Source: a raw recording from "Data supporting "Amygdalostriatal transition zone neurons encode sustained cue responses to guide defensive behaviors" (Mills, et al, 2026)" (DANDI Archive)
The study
The authors record from the amygdalostriatal transition zone (ASt), which lies between the amygdala and the tail of the striatum, in freely moving mice. They use tones paired with reward or shock, or contextual fear conditioning, and ask how Drd1a- or Drd2-expressing neurons represent threat and reward cues and how this relates to defensive behaviour.

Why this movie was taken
It is one recording of many in that collection, not chosen for what it shows. Male Drd1a-Cre mouse K035 (about 60 days old) is in the conditioned context (A) on day 4. A head-mounted one-photon Miniscope images a calcium indicator (not named) that brightens when a neuron is active. Left: fluorescence, mostly out-of-focus glow. Right: local change from each pixel's baseline (30th percentile in this clip), smoothed over space and 3 frames, diffuse background subtracted; active cells are bright spots, paired light and dark edges are residual motion. The clip has 178 frames over 59.57 s, about 0.34 s apart, each averaging 5 raw frames, and starts 522 s into the recording. The movie is motion-corrected, with fixed contrast; no bleaching correction was added. No stimuli are logged and no behaviour is given. Scale not recorded; the view may be rotated or mirrored.

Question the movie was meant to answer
Which Drd1a-expressing cells, if any, change in activity while the mouse is in the conditioned context, and when and for how long?

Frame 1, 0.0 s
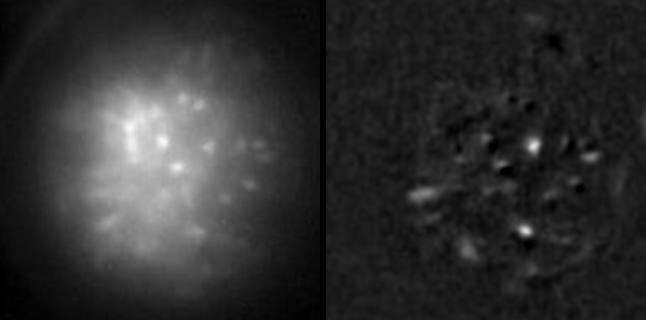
The field holds Drd1a-expressing neurons of the amygdalostriatal transition zone. Most are probably GABAergic, medium spiny-type projection cells, as in neighbouring striatum. Such cells rest at hyperpolarised potentials and fire sparsely, needing convergent excitatory input from cortex, thalamus or amygdala to spike; dopamine acting on D1 receptors raises cAMP and makes strong inputs more effective. Spiking opens voltage-gated calcium channels, and the indicator reports the resulting calcium rise, outlasting the spikes themselves. The recording asks whether returning to a context associated with shock recruits particular cells, and for how long; with no behaviour or stimuli logged, any event can be timed but not assigned a cause.

At the start, activity is sparse. Two compact, soma-sized cells, one near the centre and one in the lower part of the cluster, stand clearly above their own baselines, so they were probably already in calcium transients when the clip opened. The lower one has a dark flank, so movement may add to its signal. A few broader, weaker patches could be deeper cells or neuropil. Two of the brightest somata in the raw view show only paired light and dark edges: high resting fluorescence shifted by tissue motion, not evidence of firing.

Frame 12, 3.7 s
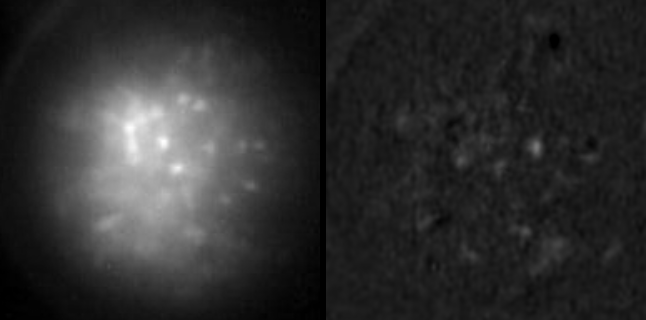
Both cells active at the start are coming down from their calcium transients, at different rates. The lower one loses about half of its signal within 2 s and is only weakly raised by 3.7 s. The central one takes about 3 s to halve and still stands out. Neither visibly rises again, so their strong firing probably ended before or near the clip's start, leaving pumps and exchangers to clear calcium while the indicator unbinds it. The slower decline could reflect a larger calcium load or a few continuing spikes. A weaker soma at the cluster's outer edge, also raised at the start, is back at baseline by about 3 s. The elongated patch at the cluster's opposite edge and the weaker one below it fade as well, consistent with declining activity in deeper cells or neuropil, though focus shifts could contribute.

The paired edges nearly vanish at 3.7 s while the central cell persists, which supports motion for the former and real calcium for the latter. A faint, broad patch emerges near the lower margin from about 3 s; it may be out-of-focus activity. No compact new cell is clearly recruited.

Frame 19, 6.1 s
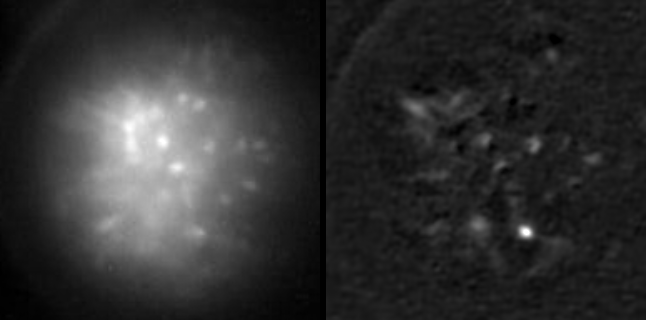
Two Drd1a-expressing cells enter calcium transients one after the other, and both are repeat firers. The outer-edge cell, already raised at 0 s, rises again from about 4.0 s, peaks near 4.4–4.7 s and has mostly decayed by 6.1 s. A dark flank means movement may add to its signal. Between 4.7 and 5.4 s the lower-cluster soma that was recovering at the start brightens steeply and stays high to 6.1 s. The raw view brightens there too, and the signal has no matching dark edge, so this is the clearest firing onset so far. The fast rise probably reflects a spike burst loading the soma through voltage-gated calcium channels. The sustained level could be further spikes or slow clearance.

The staggered onsets suggest separate inputs rather than one synchronous volley. From 5.7 s, streaks and edge pairs spread across the upper cluster while the field's rim appears, so motion or a focus change shapes much of that pattern. A round, diffuse patch beside the lower cell rises within a second, far more than the small displacement then could produce, so it is probably a deeper neuron's transient, though a focus change is not excluded.

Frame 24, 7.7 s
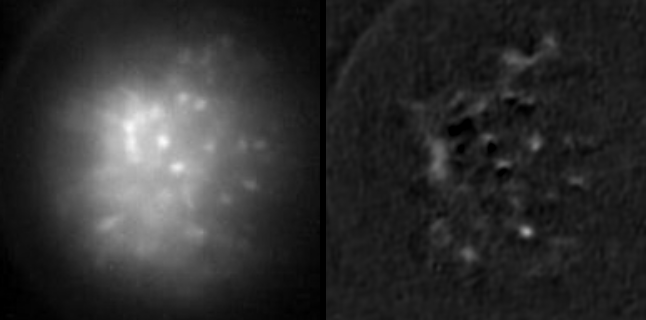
The Drd1a-expressing cell that fired at about 5 s is now recovering: its soma dims steadily from 6.1 to 7.7 s but stays above baseline. With no second rise, its burst has probably ended or thinned, leaving calcium to be pumped out and the indicator to unbind. The round patch beside it loses half its signal in just over a second and is gone by about 7.7 s while the motion edges persist, so a deeper cell's brief transient is the likely source.

As these signals fall, a small spot near the cluster's lower margin appears at 7.4 s and strengthens by 7.7 s without a dark partner, probably a cell starting to fire; a broad patch at nearly the same place was fading at the start. A branched patch at the upper edge grows from 6.7 s and brightens in the raw view too; deeper cells or neuropil could produce it, as could a focus shift. The elongated patch rising from 7.1 s beside the brightest tissue is too strong for the small lateral displacement, so a deeper cell or process, or a change of focus, is more likely.

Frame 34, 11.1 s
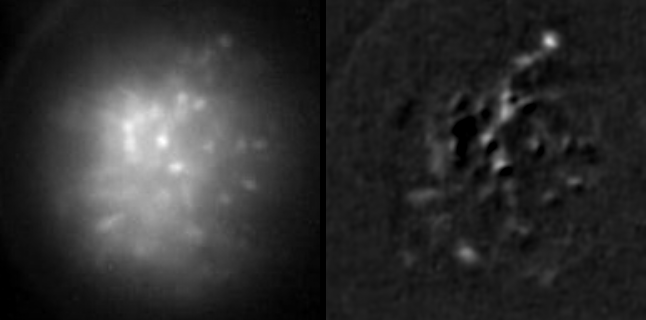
Two Drd1a-expressing cells are now active at opposite edges of the cluster, while the one that fired at about 5 s is nearly back to baseline by 11.1 s, without a second rise. The small spot at the lower margin proves to be a real transient: this cell brightens to a peak around 8.4–8.8 s, then dims slowly but is still clearly raised at 11.1 s. A fast rise with a slow fall fits a spike burst followed by gradual calcium clearance, perhaps with some continued firing.

At the upper edge, the branched patch resolves into a compact soma with a line running toward the cluster. It has been climbing since about 6.5 s and is still rising, in the raw view too; so slow a build-up probably reflects repeated spikes accumulating calcium. The elongated patch beside the cluster that was fading at the start rises again near 10.1 s, probably a repeat transient in a deeper cell or process. A branched streak in the upper cluster appears from 10.4 s and is strong by 11.1 s in both views. Edge pairs show that the tissue moves too, but a similar displacement near 2.7 s produced no streak, so a real transient in a cell or its dendrites is probable.

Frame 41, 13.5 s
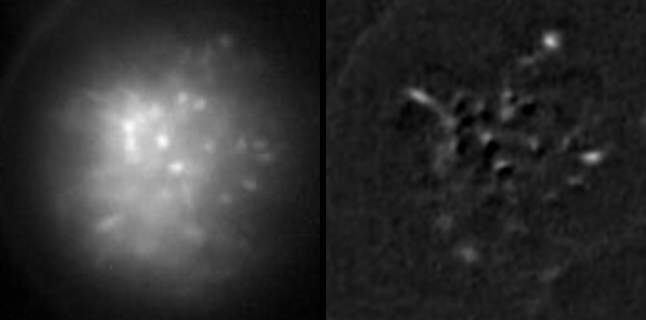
The outer-edge Drd1a-expressing cell that fired near 4.4 s fires again while the upper-edge cell passes its peak. The outer-edge soma is at baseline until 12.8 s, appears at 13.1 s and is much brighter by 13.5 s. A matching spot emerges in the raw view with no strong dark partner, so a spike burst is probably driving calcium entry and may still be under way. The upper-edge cell is brightest near 12 s and has begun to dim by 13.5 s, so its long run of spikes has probably thinned. The lower-margin cell keeps fading, with no second rise.

The branched streak in the upper cluster loses about half its signal in 2–2.5 s, a smooth decay that suits calcium clearance although motion edges still surround it. From about 12.5 s an elongated body on the opposite side lights up together with thin processes that run from it into the brightest tissue and branch there, one branch heading for the central cell. All appear at once in both views while displacement barely changes, so this is probably a neuron with its dendrites filling with calcium rather than tissue movement.

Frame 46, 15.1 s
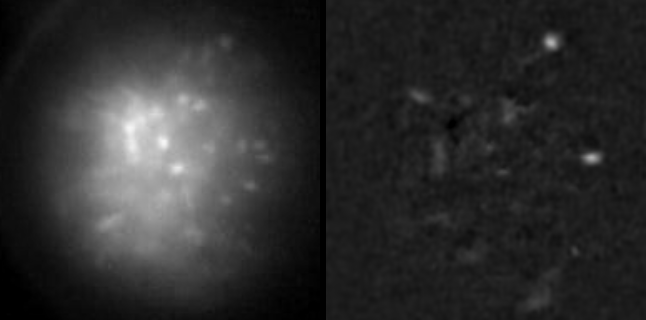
The tissue steadies, making the raised Drd1a-expressing cells easier to trust. The outer-edge soma that fired at about 13.1 s stays near its peak to about 14.8 s, with a small further rise near then, and is only a little dimmer by 15.1 s, so a few more spikes probably top up its calcium. The upper-edge cell is now declining slowly, about a quarter below its 12 s peak, as expected when spiking no longer keeps pace with clearance. A thin process between it and the cluster remains after the motion edges vanish at 14.1 s, then fades. This could be its dendrite, though continuity is not certain. The lower-margin cell is almost back to baseline.

The elongated body that lit up at about 13 s also outlasts the motion and declines gradually, which favours a real transient. Its thin branches fade first; fine dendrites, with more membrane for their volume, can clear calcium faster than a cell body. A faint streak below the cluster gives way to a broader patch by 15.1 s, possibly deeper neuropil or a cell beginning to fire, but focus shift remains possible.

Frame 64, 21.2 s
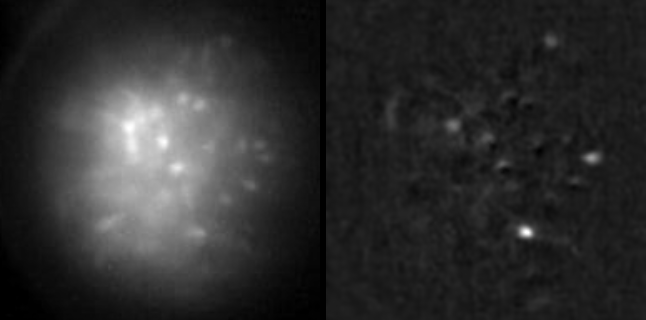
The outer-edge Drd1a-expressing cell fires again, while the upper-edge cell winds down. The outer-edge soma dims sharply by 16.2 s, recovers by 17.2 s, is brightest near 18 s, then partly decays, rises slightly again near 20.5 s and stays raised to 21.2 s. These rises probably reflect renewed spike bursts. The quick drop before them suggests that continued spikes, more than slow clearance, sustained its signal until 15.1 s, though motion may exaggerate the dip. The upper-edge cell fades steadily, as expected if spiking stops replenishing its calcium.

The lower-cluster soma that fired at about 5 s is at baseline at 20.2 s and the strongest signal by 21.2 s, brightening in the raw view too: a clear repeat burst after about 16 s. A faint line beside it could be a dendrite. The diffuse source next to it, last seen near 6 s, also brightens briefly at about 18.5 s in steady tissue, which makes a deeper neuron there more convincing.

The broad patch below the cluster fades without resolving into a cell. The spot that replaces the dark area in the brightest tissue coincides with returning motion edges, so its activity is uncertain.

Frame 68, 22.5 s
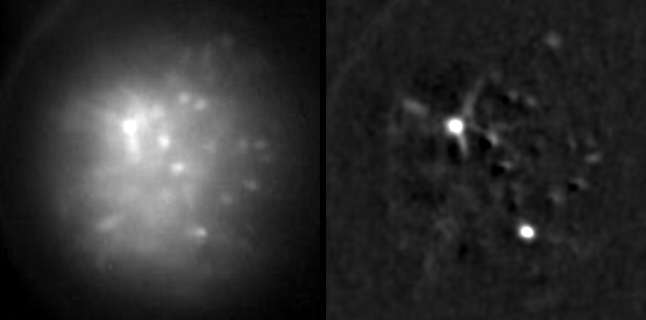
A Drd1a-expressing cell in the brightest tissue fires strongly, and its calcium signal extends into what are probably its dendrites. Its soma climbs steadily from 21.2 s to the display ceiling by about 22.2 s and brightens in the raw view too, so the spot I left uncertain at 21.2 s was the start of a real transient. Thin processes radiating from it appear by 21.5 s, while motion edges are weak, and strengthen with the soma. In striatal projection neurons, backpropagating spikes and synaptic input open dendritic calcium channels; either could act here, and 0.34 s sampling cannot show where calcium rose first. Dark flanks growing from 22.2 s suggest displacement now sharpens some branches.

The lower-cluster cell peaks at about 21.9–22.2 s, and its saturated area is already shrinking at 22.5 s, so its burst overlaps this one, though it began earlier and is ending first. The outer-edge cell fades, as expected once spiking wanes. An elongated patch beside the new cell rises from 21.9 s, possibly a deeper cell or process.

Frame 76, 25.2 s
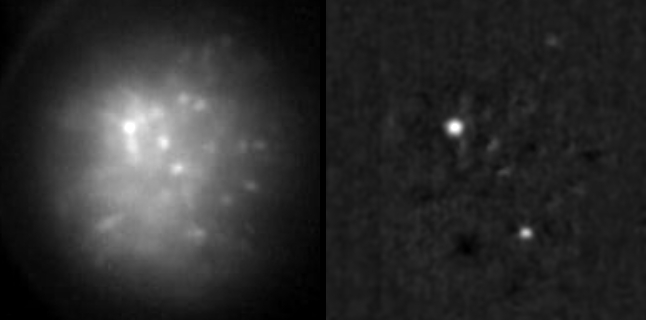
The two strongly active Drd1a-expressing cells are both recovering, at different rates. The lower-cluster soma leaves its ceiling after about 22.9 s and dims steadily to 25.2 s, still well above baseline, as expected when spiking wanes and calcium is cleared. The cell in the brightest tissue still reads at or near the display ceiling, but its saturated core shrinks steadily after about 22.5 s and its flanks dim with it. Its transient therefore peaked within about 1.5 s of onset and has been falling since, more slowly than its neighbour's. A larger calcium load, slower clearance or some continued spikes could each explain the difference.

Its radiating processes fade mostly between 22.9 and 24.2 s, together with the motion edges, so displacement probably strengthened them at their brightest, although they had appeared before the tissue moved. Faint extensions above and below the soma remain at 25.2 s in steadier tissue, which still allows a weak dendritic signal; thin dendrites, with high surface-to-volume ratios, can also clear calcium faster than the soma. The elongated patch beside it is gone by about 24.2 s, leaving its origin unresolved. No new cell is clearly recruited.

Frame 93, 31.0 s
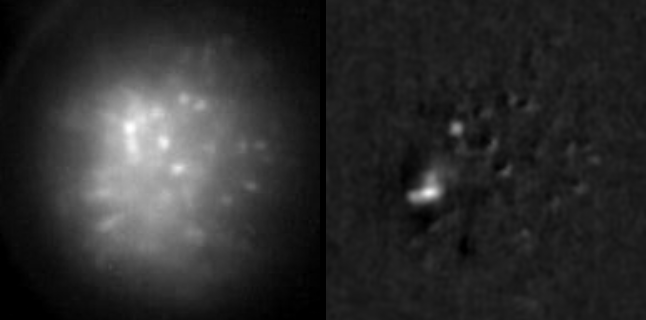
The two Drd1a-expressing cells that fired strongly are both recovering as activity appears elsewhere. The cell in the brightest tissue drops below the ceiling by about 26.5 s and continues the smooth decline under way since about 22.5 s, still raised at 31.0 s. With no second rise, this looks like slow calcium clearance and indicator unbinding after one strong burst, perhaps with a few residual spikes. The lower-cluster cell reaches near-baseline.

The outer-edge cell fires again: its soma rises from about 28.3 s, is brightest at 28.9 s and largely fades by 30.0 s, in both views and in steady tissue, so a brief spike burst is likely. A faint line toward the cluster could be its process. Just before it, near 27.6 s, a soft patch at the opposite lower margin brightens and fades within about 2 s, probably a deeper cell's transient.

Between 30.0 and 31.0 s, an angled signal below the brightest tissue becomes the strongest, with a matching raw-view patch. One arm is the elongated patch that was active at 0 and 10 s; the upright part is new and rises slightly later, so two overlapping cells, or a soma and process, are likely. Displacement is too small to produce it.

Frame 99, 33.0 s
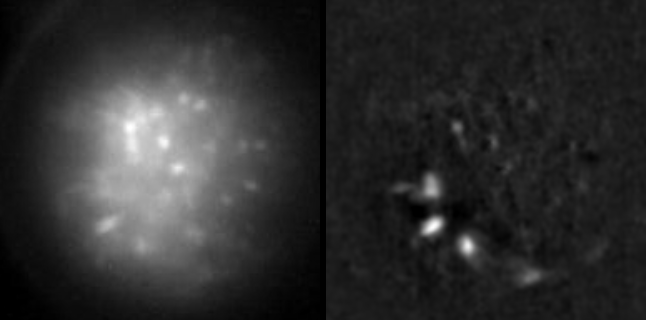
Several Drd1a-expressing cells in the lower cluster become active within about a second, the closest grouping of onsets so far. A compact soma emerges at 32.0 s and climbs to a strong signal by 32.6–33.0 s; an elongated neighbour appears at 32.6 s and nears the display ceiling by 33.0 s. Both brighten in the raw view while motion edges elsewhere stay weak, so spike bursts are probably loading them with calcium. Shared excitatory input could explain the grouping, but smoothing over three frames blurs onset order. Both sites began partly dark, so returning focus or position may add to the rise. A softer patch at the lower margin also grows from 32.6 s, possibly a deeper cell or process.

The angled signal above them fades from about 31.6 s, its side arm faster than its upright part. It persists as motion settles, supporting real activity there; the different decays suggest overlapping cells, or a soma and process. The cell in the brightest tissue continues its slow recovery.

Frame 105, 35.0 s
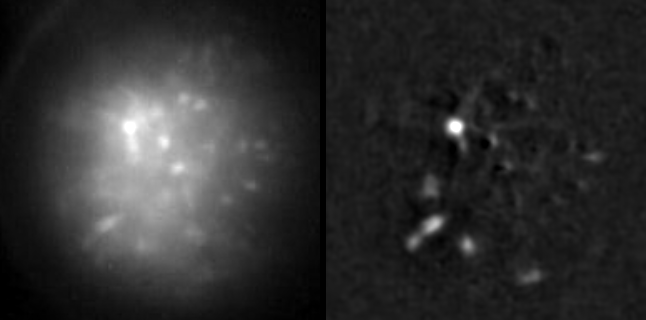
The Drd1a-expressing cell in the brightest tissue fires again, about 13 s after its first onset and before that transient has fully cleared. Its soma is only slightly raised until 34.0 s, then climbs to the display ceiling by 35.0 s and brightens in the raw view, so a renewed spike burst is probably loading it with calcium. Faint radiating lines return by 35.0 s while the tissue is offset but fairly steady, which modestly strengthens the case for a dendritic signal.

The lower-cluster group is recovering. The compact soma dims from 33.0 s and the elongated cell from about 33.3 s, and these smooth declines make real transients likelier than a passing focus shift. A second lobe beside the elongated cell emerges at 33.3 s and peaks near 33.7–34.0 s. Backpropagating spikes would cross that distance in milliseconds, and this lobe lit up alone near 27.6 s, so it is probably a separate neighbouring cell. The angled signal loses its side arm by 34.0 s.

The outer-edge cell gives another brief transient, peaking around 34.3–34.7 s.

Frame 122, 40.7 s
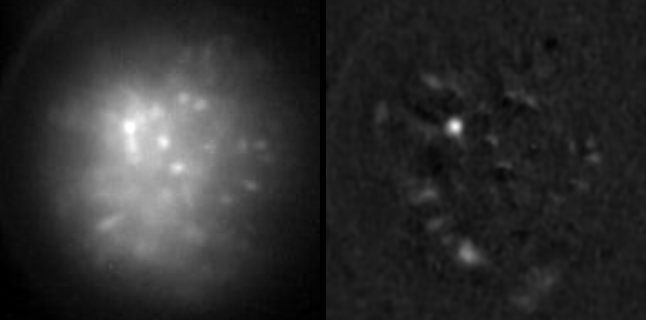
An elongated Drd1a-expressing cell or process in the lower cluster fires strongly while its neighbours recover. Its signal, absent at 36.0 s, is bright by 37.0 s with a raw-view match, then decays to half in about 2 s, as expected after a short spike burst. It lies where the side arm of the angled signal was at 31 s, while the upright part keeps fading, so these are two sources and the side arm has fired again.

The cell in the brightest tissue looks saturated to about 37.7 s, but its saturated core shrinks from about 36 s, so its second transient, too, peaked within about 1.5 s and then declined slowly. Its lower extension fades by 38.7 s together with the motion edges, so that branch remains uncertain.

The outer-edge cell fires again, brightest near 38.4–38.7 s and largely faded by 40.7 s. As the compact lower soma wanes, a broader patch grows beside it from about 39 s. It sits where the lower-margin cell was active near 8.5 s, clearly offset from the compact soma, so it is probably that deeper cell. The upper patches at 40.7 s arrive with dark bands, so displacement probably contributes.

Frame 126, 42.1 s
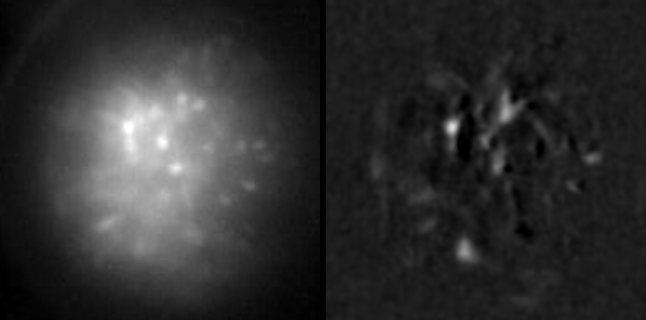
The system changes little until about 41.4 s, when a branched Drd1a-expressing structure in the upper cluster becomes active as the tissue moves. Until then, activity carries over: the cell in the brightest tissue dims slowly, probably still clearing calcium after its second burst, and the broader patch beside the compact lower soma persists, so it is more likely a real transient than a focus shift. The elongated signals above it and the soft patch at the lower margin keep fading. The outer-edge cell brightens slightly by 41.7 s, probably another weak burst.

From 41.7 s, streaks spread across the upper cluster with dark partners on the same side, and the raw somata shift together, by about a soma's tenth at most, so displacement explains many of these edges. It does not explain the brightest branched patch among them, which lies in dimmer tissue with little edge to shift, appears in the raw view and is the same structure that lit up near 11 s. A repeat transient in a cell or its dendrites is probable there. The lower extension of the brightest-tissue cell strengthens with the shift, along a process already bright at rest, so for that branch movement remains the simpler reading.

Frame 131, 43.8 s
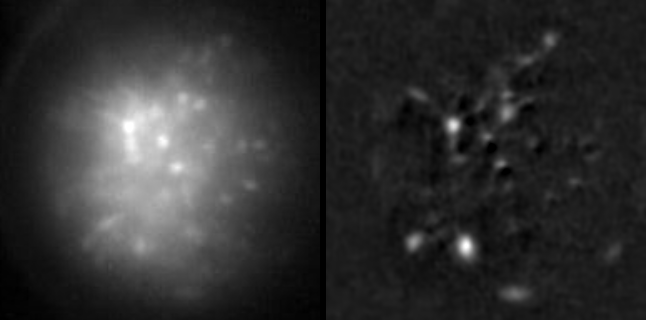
Drd1a-expressing cells at several separate sites become active within about two seconds, a wider grouping than the one near 33 s. In the lower cluster, the compact soma that fired near 33 s, next to the broad patch, climbs from 42.1 s to near the display ceiling by about 43.1 s and brightens in the raw view, so a fresh spike burst is probably loading it with calcium. Its neighbour, active near 27.6 and 34 s, reappears at 43.1 s and is clear by 43.4 s, while an elongated patch at the lower margin builds from 42.7 s.

At the upper edge, a small soma and a thin line toward the cluster strengthen from 42.7 s: the cell active from about 7 to 15 s, with what may be its dendrite. The branched patch of the upper cluster stays raised as the displacement relaxes, which favours real calcium. Shared excitatory input could explain the grouping, though it begins with the largest tissue shift of the clip, so a focus change may add to the fainter peripheral patches, and movement by the animal could drive both.

The cell in the brightest tissue brightens slightly by 43.8 s as the elongated body beside it, last active near 13 s, lights up again.

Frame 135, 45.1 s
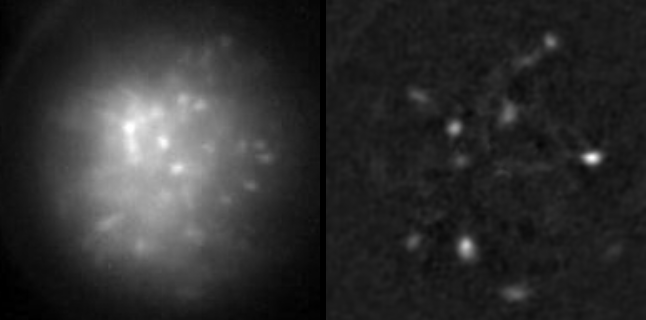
The outer-edge Drd1a-expressing cell fires strongly once more while most of the cells active at 43.8 s begin to recover. Its soma is only faintly raised at 44.1 s, strengthens through 44.4–44.8 s and is near the display ceiling by 45.1 s. A new spot appears in the raw view as motion edges disappear, so a spike burst is probably driving calcium entry and may still be under way. A very faint line toward the cluster could be a process.

The compact lower soma and its neighbour dim, the neighbour proportionally more, consistent with waning spikes. The upper-edge soma and lower-margin patch persist in steadier tissue, which strengthens the case for real activity there. So does the branched patch in the upper cluster, which has shrunk to a soft spot that outlasts the displacement.

The cell in the brightest tissue also dims. The line joining it to the elongated body peaks near 44.1–44.4 s, then fades, and fainter branches run on toward the central cell and downward. This repeats the pattern at 13 s, branch for branch, so it is probably the dendritic tree of that elongated neuron passing over or under the brightest cell, not displacement.

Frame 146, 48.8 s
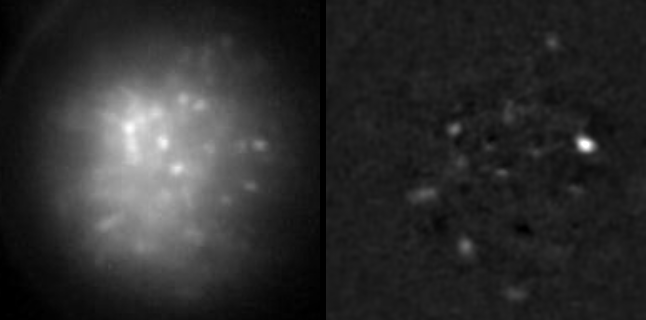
Activity passes from one Drd1a-expressing cell at the outer edge of the cluster to its immediate neighbour. The cell that fired near 45 s dims quickly and has nearly merged into the background by 48.8 s, so its burst was probably brief. The neighbour appears by 45.8 s, overtakes it by 46.4 s and is brightest at about 47.5 s; its core still reads near the ceiling at 48.8 s, but the saturated area is already shrinking, so a burst followed by slow clearance fits better than sustained spiking. Both somata are separate at 45.8–46.4 s, and the raw view brightens at one as the other fades, so this is not one cell shifting. The neighbour had stayed at baseline until now, so the earlier outer-edge bursts all came from the first cell: one fires often, the other for the first time here.

A line from the neighbour toward the cluster peaks near 47.1–47.5 s, then fades while the soma stays bright. It could be a dendrite, but adjacent dark bands implicate displacement.

The other raised cells keep recovering. The elongated patch opposite, active at 31 and 37 s, begins to rise again at 48.8 s.

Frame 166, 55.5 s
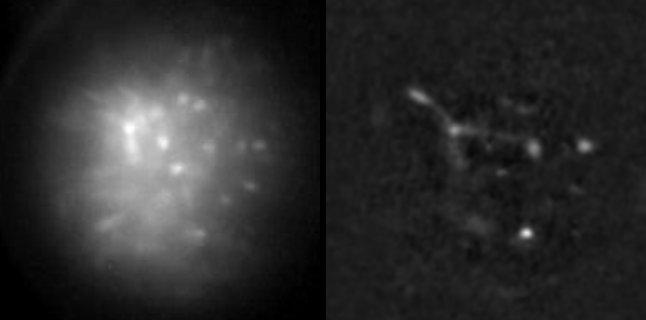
Drd1a-expressing cells that were active at the start fire again in succession while the outer-edge neighbour slowly recovers, taking 6–7 s to lose half its signal. The central cell, silent since its opening transient faded, is at baseline at 48.8 s, reaches the display ceiling by about 49.8–50.5 s, then dims steadily. The lower-cluster soma that fired near 5 and 21 s is absent at 52.2 s, at the ceiling by 53.2 s and dimming by 55.5 s. Both brighten in the raw view; brief spike bursts followed by calcium clearance are likely. The elongated patch opposite peaks near 49.5 s, then fades, another repeat transient.

At 55.5 s, thin processes again join the elongated body beside the brightest tissue to a branch point at the brightest cell, with branches running toward the central cell and downward. Motion edges are almost absent, and the pattern matches those at 13 and 44 s. The elongated body stayed at baseline during both strong bursts of the brightest cell, so it and these processes probably belong to a separate neuron whose dendrites cross that soma; the soma's small rise may come largely from the crossing. Whether spikes or local synaptic input load these dendrites cannot be told.

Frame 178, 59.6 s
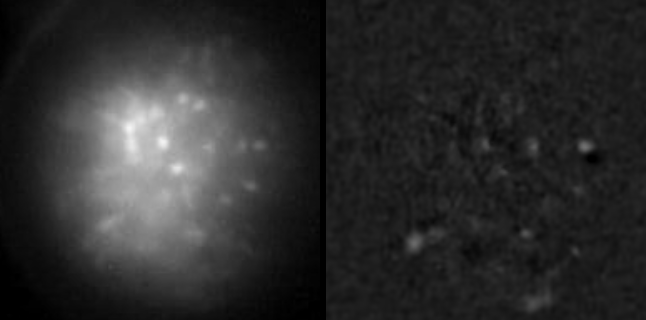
The Drd1a-expressing population grows quieter as the clip ends, with most active cells recovering. The lower-cluster soma dims steadily to a faint remnant by 59.6 s, and the central soma also fades, as expected when calcium is cleared without further bursts. The diffuse neighbour in the lower cluster, active near 6 and 18.5 s, peaks again near 56.2 s and has largely faded by 58.9 s, probably a deeper cell's brief transient.

The lines converging on the brightest-tissue cell largely vanish by 56.2 s, whereas the elongated body declines until about 58.2 s. Thin dendrites clearing calcium faster than their soma would give this order, as the same structure did at 13–15 s. The slowly decaying outer-edge cell stays raised. The dark spot growing beside it from 56.9 s lies on the neighbour that burst so often earlier, so it probably marks that cell falling silent, below its own elevated baseline, more than displacement.

From 58.9 s, a patch at the cluster's opposite lower margin brightens where a cell fired near 27.6, 34 and 43.5 s, probably a new burst; another, fainter patch nearer the rim is less certain. With no behaviour logged, neither the late lull nor the earlier staggered bursts can be tied to threat.

